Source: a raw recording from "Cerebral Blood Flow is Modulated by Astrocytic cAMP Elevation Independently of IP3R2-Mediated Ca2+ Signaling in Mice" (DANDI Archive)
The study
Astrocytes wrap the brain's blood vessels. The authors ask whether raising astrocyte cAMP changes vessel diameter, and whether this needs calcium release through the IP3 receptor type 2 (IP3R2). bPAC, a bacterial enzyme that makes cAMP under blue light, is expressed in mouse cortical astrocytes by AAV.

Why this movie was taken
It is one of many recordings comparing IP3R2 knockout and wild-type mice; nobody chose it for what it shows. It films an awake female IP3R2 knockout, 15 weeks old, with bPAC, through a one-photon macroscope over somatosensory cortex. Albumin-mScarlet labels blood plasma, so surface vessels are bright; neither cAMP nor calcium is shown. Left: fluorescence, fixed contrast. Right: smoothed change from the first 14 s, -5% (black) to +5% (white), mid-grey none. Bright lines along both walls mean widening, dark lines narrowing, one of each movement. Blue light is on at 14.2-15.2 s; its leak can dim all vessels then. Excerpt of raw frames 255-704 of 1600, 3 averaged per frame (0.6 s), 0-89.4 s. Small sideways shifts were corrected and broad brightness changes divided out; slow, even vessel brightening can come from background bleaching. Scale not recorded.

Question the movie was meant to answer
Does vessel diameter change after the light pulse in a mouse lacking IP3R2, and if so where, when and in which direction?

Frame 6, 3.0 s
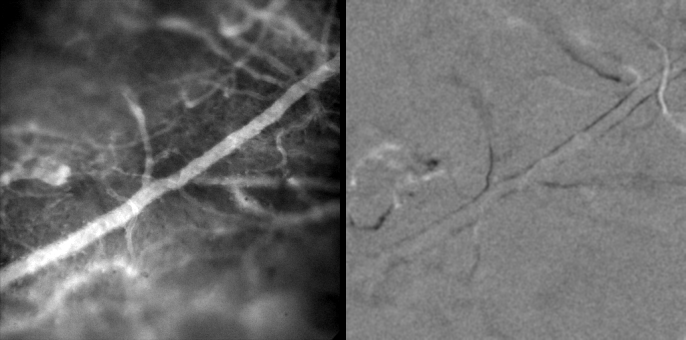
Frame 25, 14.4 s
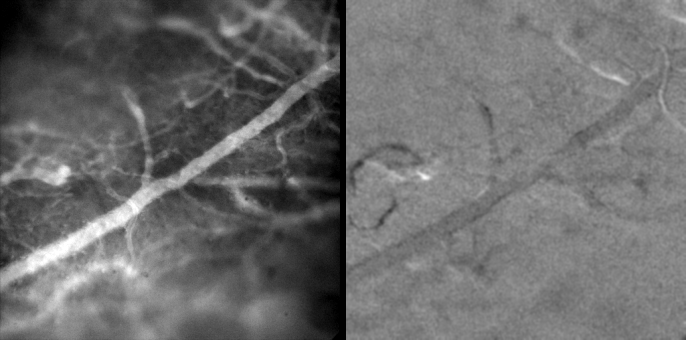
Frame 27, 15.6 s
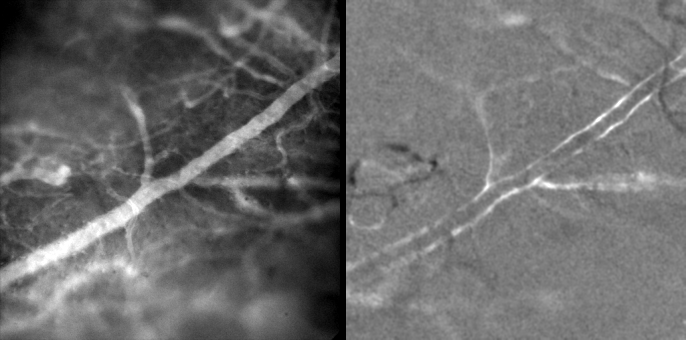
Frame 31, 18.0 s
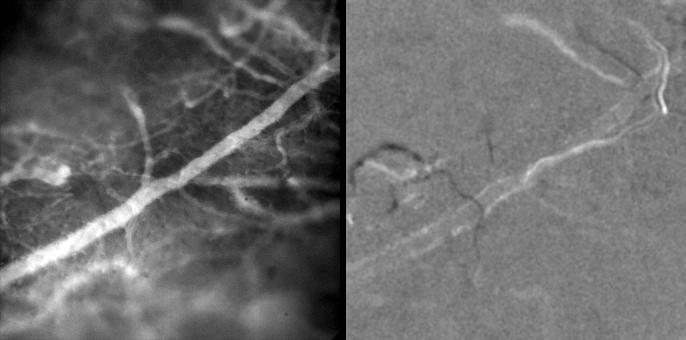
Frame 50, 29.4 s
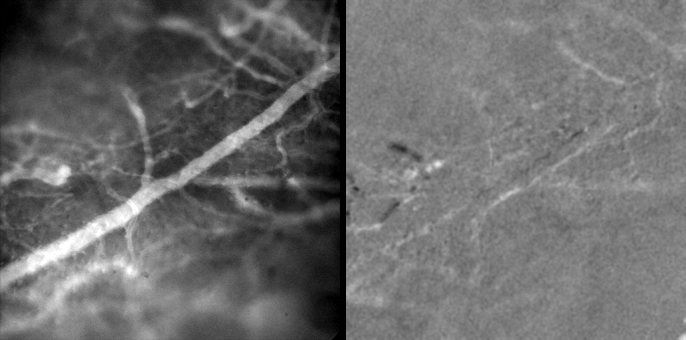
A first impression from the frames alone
Fast, brief dilation locked to the light pulse in a mouse without IP3R2. Seen: a faint bright line follows one wall at 15.0 s while the light is still on. Both walls are bright at 15.6 s (about 7% wider in the upper trunk, 4% in the lower), both side branches brighten, and little remains by 18.0 s. It is the first change beyond the 2-3% swings of the 14 s baseline. Known: IP3R2 is the main store-release channel in astrocytes, so this dilation does not need it. Inference: the onset is within about 1 s and the decay takes 1-2 s, which is quicker than expected of a lasting astrocyte cAMP signal. A startle, movement or direct light response is at least as likely. The notes record dilations within about 2 s of the pulse in other mice of both genotypes, which supports light timing but not cAMP as the cause.

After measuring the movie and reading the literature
Brief artery widening after light: probably startle
In five of six recordings, from four of five mice with or without a key astrocyte calcium channel, brain surface arteries widened for about two to three seconds around the end of a blue-light pulse; the same laboratory published a similar widening in mice without any light-sensitive protein, so it is probably startle or the light itself, though that could not be tested here.

What could not be tested comes first. No mouse without bPAC, no other wavelength and no behaviour record was available, so the cause of this dilation is untested here. In this movie alone, its timing is also not proof of a link to light: four later dilations are as large or larger, and a random-time test gives p = 0.07.

The dilation itself is real. Both walls of the upper arterial trunk move outward at 15.6 s, 6.6% wider; the lower trunk reaches 3.5% and the right branch 6.3%, each beyond its baseline, while a probable vein does not widen. The fourth segment, the upward branch, and the change at 15.0 s stay within about baseline range. A brightness-independent edge measure finds the same event, though smaller (2.4% against 5.4% for the averaged segments). Leak, averaging and the baseline display do not produce it; averaging only limits timing to 0.6 s.

The link to light comes from the other recordings. Four of five others dilate around the pulse by 8-21% (p = 0.008-0.016 each); one wild type does not, although its artery dilates at other times. In total 5 of 6 movies and 4 of 5 mice respond: three of three knockouts and one of two wild types. Seven of eight probable vein segments do not rise; one rises by 1.5% on one of two measures.

The likely cause is ordinary, but this is inference. The same laboratory found that a blue LED on the skull of awake mice dilated arterioles by 17.9% without any opsin, no less than with one, and suggested visual startle. Blue light also relaxes arterial muscle directly in naive animals and spares veins. Neither needs bPAC or IP3R2. IP3R2 knockouts keep normal sensory hyperaemia, so survival of the response is expected. Recovery in two to three seconds is fast for cAMP: endogenous astrocyte cAMP peaked near 33 s, but bPAC-made cAMP was not measured, so a small contribution remains possible.

Some evidence does not favour startle: one mouse does not respond, and no image shift marks the pulse, although larger shifts accompany the biggest spontaneous dilation in two movies of this mouse. Because shifts had already been corrected, that absence is weak evidence. Startle and direct photodilation cannot be separated.

The nearest paper, PMC10487464, leaves as new only that the brief response also occurs in knockouts with bPAC; the source title already states IP3R2 independence, and its full text was not found. The first reader's caution, light timing but not proof of cAMP, is supported.

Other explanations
1. Direct photodilation (about 25% as the main cause). For: blue light dilates surface arterioles, not veins, in naive mice without neuronal or astrocyte calcium rise (PMC5290324). Against: power here is unknown; in the laboratory's earlier set-up light was spread over 2 x 2 mm through skull, and anaesthetised arterioles did not dilate with 1 s, 1 mW light, though some anaesthesia itself blocks photodilation. It would also not readily explain the non-responder 404.
2. Astrocyte cAMP from bPAC, without IP3R2, as the fast driver (about 10%). For: light-locked, present in 3 of 3 knockout mice, all animals carry bPAC; low expression could explain 404. Against: the published opsin-free response is as large; recovery within 2-3 s is fast for cAMP (endogenous astrocyte cAMP peaked at 33 s and lasted 118 s under noradrenergic stimulation). bPAC-made cAMP was not measured, so this is not decisive.
3. Coincident spontaneous vasomotion (under 5% as a general account). Not rejected for the main movie alone (p = 0.07); rejected in 4 of the 5 others (p = 0.008-0.016).
4. Artefact of leak, drift, focus or processing (under 2%): both walls move outward, the peak follows the leak, an edge measure agrees, 7 of 8 vein segments do not rise.

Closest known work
PMC10487464 (opened), nearest: same laboratory, awake mice, albumin-mScarlet, thinned skull, blue LED, arteriole dilation; opsin-free C57BL/6 dilate as much, attributed to startle, direct light not excluded. Differs: opsin Optoα1AR, 3 s light, response up to about 10 s, no IP3R2 knockouts. Left as new: only that the brief response also occurs in 3 of 3 IP3R2 knockout mice carrying bPAC.
PMC5290324 (opened): blue light dilates surface arterioles but not veins without any light-sensitive protein. Differs: anaesthetised, olfactory bulb for diameters, fibre light.
PMC3681769 (opened): IP3R2 knockouts keep whisker and basal-forebrain hyperaemia, which makes the remainder expected. Differs: laser Doppler, no light.
PMC6981284 (opened): endogenous astrocyte cAMP is slow and rarely follows a brief air-puff startle. No vessels.
PMC4468581 (opened): ChR2 in astrocytes raises flow with 0.7 s onset. Anaesthetised, ion channel.

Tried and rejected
Leak, drift, saturation, repeated frames and brightness-dependent width (edge measure). Coincidence: possible for the main movie (p = 0.07), rejected in 4 of 5 others. Lasting diameter change: main-movie means of 1.3% (20-50 s) and 2.4% (50-89 s) do not repeat in 425 (-0.7, 0.1%) or 434 (-1.1, -2.0%); 408 is 1.5% in both periods. Genotype difference: not testable, 1 of 2 wild types responds. 434 undershoots to about -8 to -14% after the peak, on strong vasomotion. The 404 vein narrows by 1.5% at the pulse (5 baseline SD), unexplained. One vein trace in 402 jumps to about 90% after 27 s (edge-finding failure) and its later part, and so its random-time p, is not trusted. Absence of image shift is weak evidence because shifts were already corrected in the files.

